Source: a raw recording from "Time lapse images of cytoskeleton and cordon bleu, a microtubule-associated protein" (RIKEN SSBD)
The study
The authors ask how microtubules affect condensate formation and actin assembly by Cobl (cordon-bleu), an actin nucleator, at epithelial junctions. They combine live-cell imaging with assays of purified proteins.

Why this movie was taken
It is one of a set of cell-free TIRF assays in which actin is imaged with or without Cobl (full length or a fragment) and microtubules. Here all three are present; there are no cells. Green: 1 µM rabbit skeletal muscle actin, 20% Alexa Fluor 488-labelled, added as monomers. Red: 100 nM full-length mouse mCherry-Cobl. Blue: 4 µM taxol-stabilized microtubules, 10% HiLyte 647-labelled. Red over blue looks magenta; red over green, yellow. Room temperature, 0.5% methylcellulose; inactivated (NEM) myosin on the glass tethers filaments. One 82 µm field (0.16 µm per pixel), 91 frames 10 s apart, 0 to 15 min; the delay from mixing to the first frame is unknown and nothing is recorded as added during filming. TIRF shows only material near the glass. Cobl background was clipped to zero, so dim Cobl is not shown. Contrast is fixed per channel, without bleach correction; brightness cannot be compared between movies.

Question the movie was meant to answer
When Cobl and microtubules are both present, where and when does actin assemble, and how are the three signals arranged relative to one another over time?

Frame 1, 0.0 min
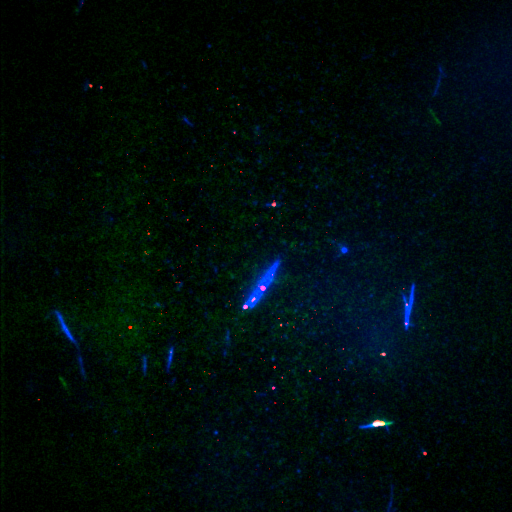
This is a reconstituted system in which actin monomers, the nucleator Cobl and ready-made microtubules meet without cells. Actin assembles slowly on its own because the first few subunits fall apart before a stable nucleus forms; once formed, filaments elongate readily, mainly from their barbed ends. Cobl is known to help subunits over that barrier by combining its three monomer-binding WH2 domains [PMC4559358]. Taxol keeps the microtubules from disassembling, so they serve as a lasting scaffold, and the movie asks whether Cobl gathered on them makes them sites of actin assembly.

Actin is still largely unassembled near the glass: its signal is mostly diffuse, with only two faint short filaments lying away from any evident Cobl. Cobl is already concentrated in puncta. Several larger ones sit on microtubules, including the broad, tapered structure about 10 µm long, too wide for a single microtubule and so probably a bundle; many smaller ones lie on the glass. Whether these are condensates or aggregates, one frame cannot tell. The small specks carry no actin above background, but most larger puncta, on microtubules and on glass alike, already hold a spot of actin signal without a filament. These spots are probably monomers held by the WH2 domains, or seeds too short to resolve. The exception is one short microtubule structure where dense Cobl and actin coincide and actin extends past the Cobl, suggesting that assembly began there before filming.

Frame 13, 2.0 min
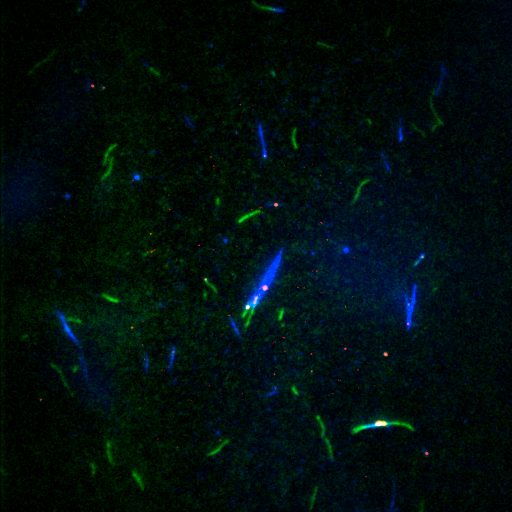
Actin assembly is now under way at Cobl-rich sites on microtubules, at a Cobl punctum on bare glass, and on open glass without visible Cobl. On the wide bundle, the Cobl puncta at one end gain actin within the first 20 s; filaments then grow out past that end, reaching about 3 µm as at least two strands. On the short microtubule structure that already carried actin, one side lengthens first and the other clears the microtubule tip later, by about 1.7 min. Its free end gains roughly 3–4 µm in 2 min, near the roughly 1.6 µm/min expected from the barbed-end rate constants at 1 µM actin [PMC4375888]. Pointed ends are far slower, so growth both ways probably means several filaments of opposite orientation, with Cobl remaining at the middle.

A Cobl punctum also settles on glass at 0.7 min with no microtubule signal beside it, already bearing a bud of actin. The bud lengthens to about 3 µm by 2 min while Cobl stays at one end, so a microtubule is not required for outgrowth from Cobl. Clustering is not sufficient either: the large mid-bundle punctum gains actin signal within about a minute, yet it and the puncta on the V-shaped pair grow no filament. Nor is a visible cluster necessary, since many filaments appear away from both partners, either nucleated spontaneously, started by Cobl too dim to display, or landed from solution. At least one actin-bearing microtubule arrives already assembled.

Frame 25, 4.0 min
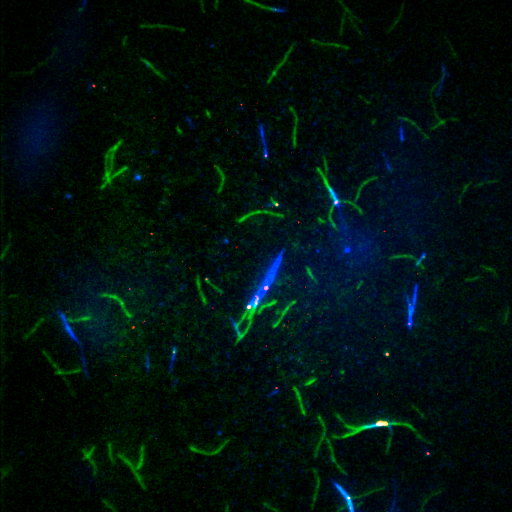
Actin elongation now dominates, and new filaments still appear, both around Cobl-bearing microtubules and across the open glass. On the wide bundle, filaments from the Cobl-rich end roughly double to about 6 µm and run into a separate short microtubule just beyond it, a contact made by growth. Cobl stays at their base, which suggests that it starts or anchors filaments rather than riding their growing ends. Another filament appears beside that end at about 2.5 min and lengthens outward, but its near end stays detached from the Cobl puncta, so its origin there is not shown. The short structure likewise keeps Cobl central as its actin arms lengthen; one arm splays into two strands and a third leaves a side microtubule, confirming several filaments.

One small Cobl punctum beside a faint microtubule gains actin by about 3.3 min and bears a short filament by 4 min, consistent with delayed nucleation, though capture is possible. By contrast, the filament on the glass-bound punctum stops lengthening at about 3.5 µm by 2.5 min while a free neighbour keeps growing. The mid-bundle and V-shaped-pair puncta still lack filaments.

The new radial array is weaker evidence. One of its arms was already a free filament on the glass, and further actin touches down about 10 s before the microtubule and Cobl become clear at 3.5 min. The array therefore probably settled there, perhaps already linked to actin. Another actin-bearing microtubule structure also arrives preassembled, so new colocalization partly reflects landing.

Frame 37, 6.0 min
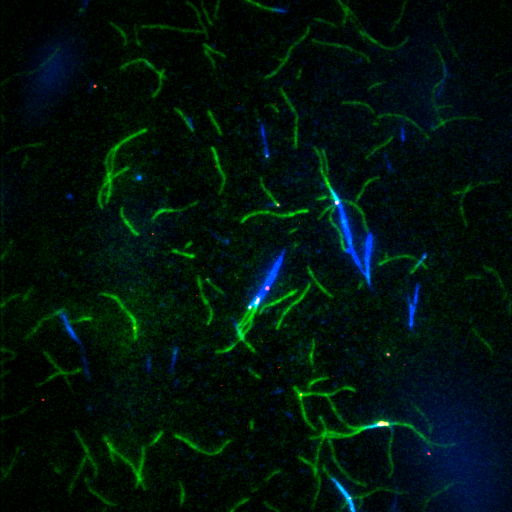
Elongation still dominates, and Cobl-rich sites remain fixed points from which actin extends. The clearest case is the small punctum noted at 3.3 min. Its filament lengthens from about 1.5 to 5.5 µm while Cobl stays at one end, and that rate, near 2 µm/min, is close to ordinary barbed-end growth at 1 µM actin. Outgrowth strengthens the case for nucleation there, although capture of a short seed remains possible. On the wide bundle, actin at the end puncta has levelled off even as filaments beyond them lengthen, and the detached filament beside that end about doubles. The mid-bundle punctum holds actin signal above that of the bundle around it but still grows no filament, so holding actin is not enough for outgrowth. Clusters therefore differ in activity, for reasons not visible here.

Microtubule recruitment is partly physical. At the radial array, a large bundle swings down onto the glass after 5.3 min, still joined to the Cobl node, which supports the earlier view that it was tethered there and settled. Elsewhere, a free filament lengthens until it meets a microtubule end, so contact alone does not reveal where actin started.

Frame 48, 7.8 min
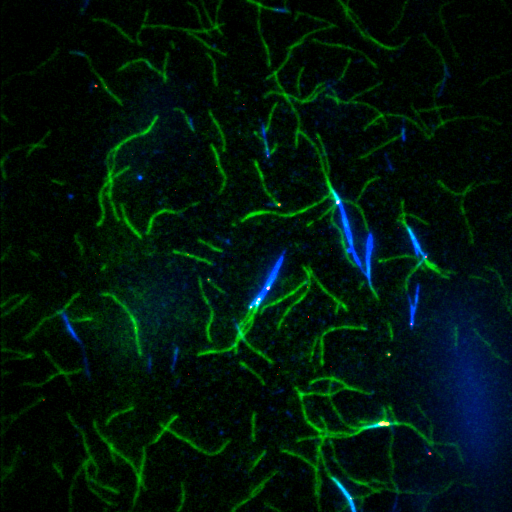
Elongation is still the main process, at a rate that has hardly changed, so monomer is evidently not yet limiting. The filament from the small Cobl punctum grows from about 5.5 to more than 8 µm, and those leaving the wide bundle's active end gain about 3 µm, while Cobl stays put in both cases. The filament on the glass-bound Cobl punctum is still about 3.5 µm long, so a Cobl-bearing filament can stop while free ones around it grow. The mid-bundle and V-shaped-pair puncta remain without filaments, so time alone has not activated them.

Some of the new contact is not local nucleation. A free filament near the radial array grows until it reaches the Cobl node, and actin along that array's bundle emerges past the far tip, where no Cobl is visible. The small actin-bearing microtubule near the V-shaped pair gains a thick actin tuft within about 20 s by 7.5 min, and a longer microtubule bundle follows by 7.8 min. This is too fast for growth and probably reflects a preassembled complex settling around its Cobl punctum. A hooked filament about 12 µm long also lies down on open glass within 20 s, at 7.3–7.5 min, so solution assembly contributes as well.

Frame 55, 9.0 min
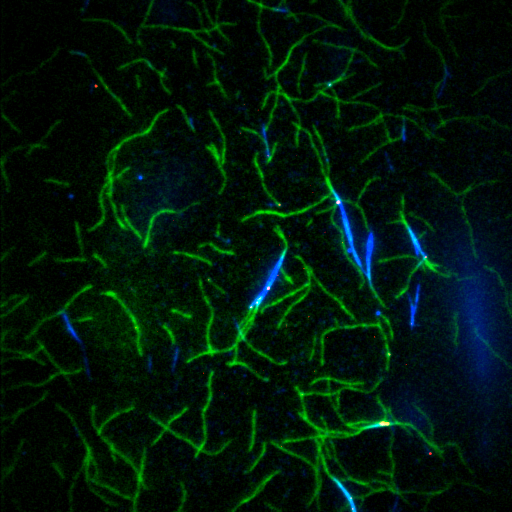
Filaments keep elongating at about the earlier rate, but the new links between actin and the other two partners now come mainly from capture and settling. The filaments fanning from the wide bundle's active end each gain about 2 µm, so usable monomer remains. At 8.0 min a short filament lies down against that bundle's side, beyond the mid-bundle punctum, and at 8.3 min the bundle's opposite, previously bare tip acquires a filament about 4 µm long within 10 s. That is far too fast for elongation, and no Cobl shows at that tip, so the filament probably landed from solution, though undisplayed Cobl could help hold it.

An isolated Cobl punctum already carrying some actin makes a similar point. By 8.7 min about 6 µm of filament joins it to a newly arrived microtubule speck, and by 9.0 min actin runs on past the punctum. Cobl there may tether a settling filament, but nucleation is not shown. The mid-bundle and V-shaped-pair puncta remain without outgrowth. Cobl signal has fallen to about half or less of its starting value at the mid-bundle, end and small puncta and further at the dim V-shaped pair, whether or not they bear filaments, so bleaching or general loss is likelier than an effect of actin growth.

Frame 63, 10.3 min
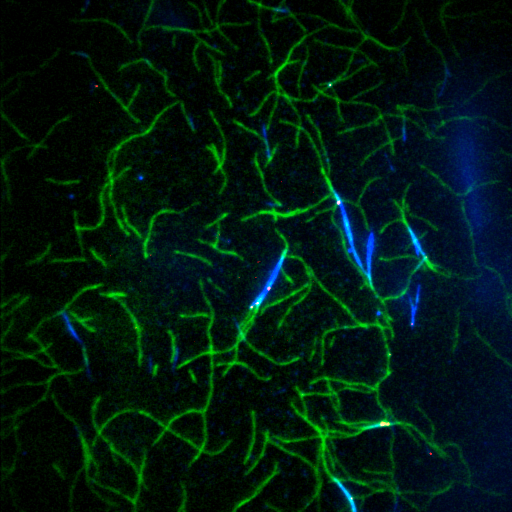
Elongation now links structures that had been separate, turning local arrays into a loose meshwork. A filament that runs along the short microtubule near the V-shaped pair grows roughly 2 µm at its free end, still near the earlier rate, and by about 10.2 min touches actin leaving the radial array's bundle. The two Cobl-bearing structures are thus joined through actin, although contact need not mean crosslinking. Filaments also fan out at the far end of the longer bundle there. A thin side filament that already lay against that bundle's flank emerges on its other side by 10.2 min, so it is probably a growing filament crossing the bundle rather than one nucleated on it.

On the wide bundle, the outer filaments of the active-end fan gain about 2 µm. A neighbouring free filament lengthens until it reaches the opposite tip, where no Cobl shows, so actin contact there arose from outside rather than by nucleation at the tip. The mid-bundle punctum still holds actin signal but no filament. The V-shaped pair shows its Cobl spot again, without outgrowth, but it remains well below its early level, so this is a brief rise near the display cutoff within a lasting decline.

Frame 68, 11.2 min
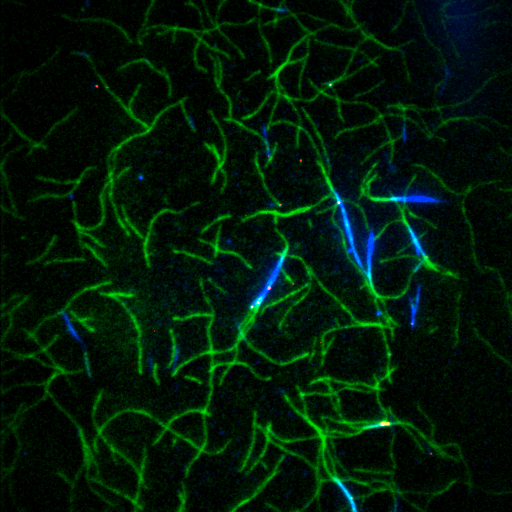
Settling of preassembled actin–microtubule complexes again adds the largest new structure, while ordinary elongation continues around it. Next to the radial array, short actin strands reach the glass by 10.8 min and gather into a tuft by 11.0 min. Within the next 10 s a microtubule bundle about 9 µm long lies down joined to that actin, which also overlaps the bundle's near part. Actin probably caught the myosin-coated glass first and pulled its attached bundle down, as inferred for the radial array. No Cobl shows at the joint, so dim Cobl, or simple entanglement in the crowded solution, could hold the two together.

The outer filaments at the wide bundle's active end gain about 2 µm each, so monomer is still not visibly limiting. On open glass, a Cobl punctum that settled by 10.5 min has no filament yet. The mid-bundle and V-shaped-pair puncta also remain without outgrowth, so the distinction between active and inactive clusters persists.

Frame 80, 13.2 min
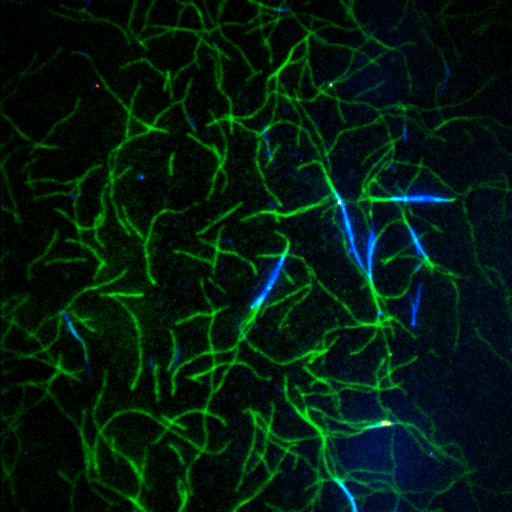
Elongation continues at the earlier pace, and actin now extends past the far tip of the recently settled bundle beside the radial array. At 11.2 min actin was evident only on its near part; just 10 s later it runs along the whole bundle to the far tip. That is far too fast for growth, so filaments already linked to the bundle came to the glass with it as the tilted end lay down. Only about 1 µm is then added beyond the tip, as slow growth would give. No Cobl shows there, so close actin–microtubule alignment does not by itself indicate local nucleation.

The outer filament of the wide bundle's fan runs into a neighbouring free filament by about 12.2 min, extending the meshwork. Free filaments still gain about 1.7–2 µm per minute, matching earlier rates, so monomer depletion is not evident even now.

Cobl remains dense and central on the short actin-bearing structure. Its mid-bundle punctum is now often less than a fifth as bright as at the start, with flicker, and the V-shaped pair's spot is no longer evident. Dissociation, bleaching and clipping of dim signal could all contribute. Actin at the mid-bundle punctum has not fallen with it, and neither site showed clear outgrowth beforehand.

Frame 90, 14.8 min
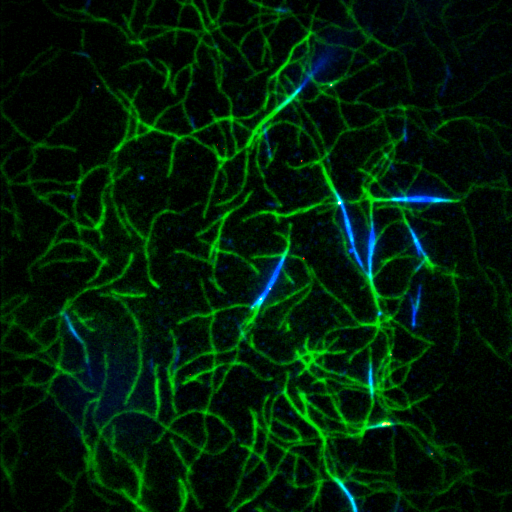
Settling of preassembled complexes again outpaces local growth. By 13.5 min a microtubule bundle lands joined to a thick actin trunk. Its far end stays blurred, so probably tilted off the glass, as expected if actin caught the myosin first. By 14.5 min another, about 5 µm long, arrives near the short Cobl-rich structure with looping filaments. Neither shows Cobl where it meets actin. By 14.0 min a star of short actin arms forms with no visible Cobl or microtubule, so a radial shape alone does not mark a Cobl-driven site.

Elongation continues: a filament from the actin node just beyond the radial array's far end gains about 3 µm, so monomer is not exhausted. Cobl on the short structure is dimmer than at the start but still the brightest in the field. Signal near the wide bundle's middle shows again, but at roughly a tenth of its starting brightness, so these returns are flicker within a steady decline; still no filament grows out there. Faint actin now overlaps one arm of the V-shaped pair, from contact or local assembly. Overall, some Cobl-rich sites, on microtubules and at least once on glass, favour early actin outgrowth, but much later association is capture.

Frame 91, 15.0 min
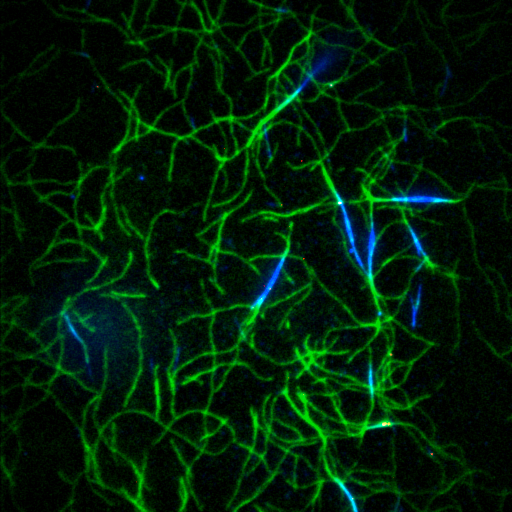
Little elongates visibly in this final 10 s, as expected at about 2 µm/min, where a filament would gain only about 0.3 µm. The main changes again come from solution. A blurred patch of microtubule signal lies about 10 µm from where a similar patch lay in the previous frame, now beside the actin-bearing microtubule left of the wide bundle. It is probably a microtubule mass drifting above the glass, possibly carrying some actin, and such unattached material could supply the preassembled complexes that settled earlier. On open glass, a filament segment about 4–5 µm long appears against an existing curved filament, too fast for growth and so probably captured; its branch-like look does not imply branching nucleation.

Cobl keeps its positions on the wide bundle and the short structure, and the mid-bundle site still lacks outgrowth. The movie therefore ends with Cobl localized at a few microtubule sites, while actin has spread far beyond them through elongation and landing.

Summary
In this cell-free system, actin elongates readily once nucleated, Cobl forms local clusters, and taxol-stabilized microtubules provide lasting surfaces. At 0.0 min Cobl puncta already sit on microtubules and glass, the larger ones holding a spot of actin, while actin is otherwise mostly diffuse; one short Cobl-bearing microtubule structure already carries filaments. Over the first 2 min, actin grows out from that structure, from the Cobl-rich end of a wide microtubule bundle and from a Cobl punctum on bare glass, while other filaments appear without visible Cobl. From 4 min on, elongation at about 1.7–2 µm/min continues with no clear slowing, a rate typical of barbed ends at this actin concentration [PMC4375888], and Cobl stays at the filament bases. Several other Cobl puncta remain without outgrowth. Preassembled actin–microtubule complexes also land, first in the opening minutes, then at about 3.5 and 7.5 min and again at about 11, 13.5 and 14.5 min. From about 10 min, contacts between growing and landed filaments make a loose meshwork. By 15.0 min actin has spread far beyond the few Cobl sites still visible, most of which have dimmed several-fold.

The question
The movie answers the arrangement and timing well, but the cause only partly. Actin assembles early at some sites where Cobl sits on microtubules, and filaments extend outward while Cobl remains at their base (0.0, 2.0 and 6.0 min). A Cobl punctum on glass does the same (0.7–2.0 min), so a microtubule is not required. Actin also appears away from visible Cobl and microtubules from the start, and some Cobl puncta on microtubules hold actin yet never grow a filament (6.0 and 9.0 min), so visible clustering is neither necessary nor sufficient. Later overlap often reflects landing or contact (13.2 and 15.0 min). Whether Cobl nucleates or captures filaments, and whether microtubules enhance its activity, requires the matched conditions without Cobl or microtubules.

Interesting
First, Cobl puncta on the same bundle differ: those at one end bear filaments within 2 min, while the middle one gains actin signal but never shows clear outgrowth. Microtubule ends or cluster composition may matter; the middle one may hold monomers without making stable nuclei. I am confident of the difference, not the cause; many bundles could be scored by punctum position and Cobl content, with photobleaching recovery to compare Cobl exchange.

Second, Cobl signal declines throughout. The number of visible Cobl spots falls by more than half by 6.0 min, although about half of those in any frame are gone 10 s later, so many are brief visitors or noise above the cutoff. Lasting puncta also dim, with or without filaments, to roughly a tenth of their start for those on the wide bundle, while their actin does not fall with them. Cobl may disperse or redistribute onto actin, but bleaching and the clipped display explain a general fade at least as well. Unclipped data, sparse illumination and a no-actin control would separate these.

Third, microtubule bundles land joined to actin without visible Cobl, especially after 11 min. Sub-threshold Cobl might crosslink them, though methylcellulose crowding and entanglement could suffice. I am confident of the landings, unsure of the linkage; omitting Cobl or methylcellulose and counting joined landings would test it.

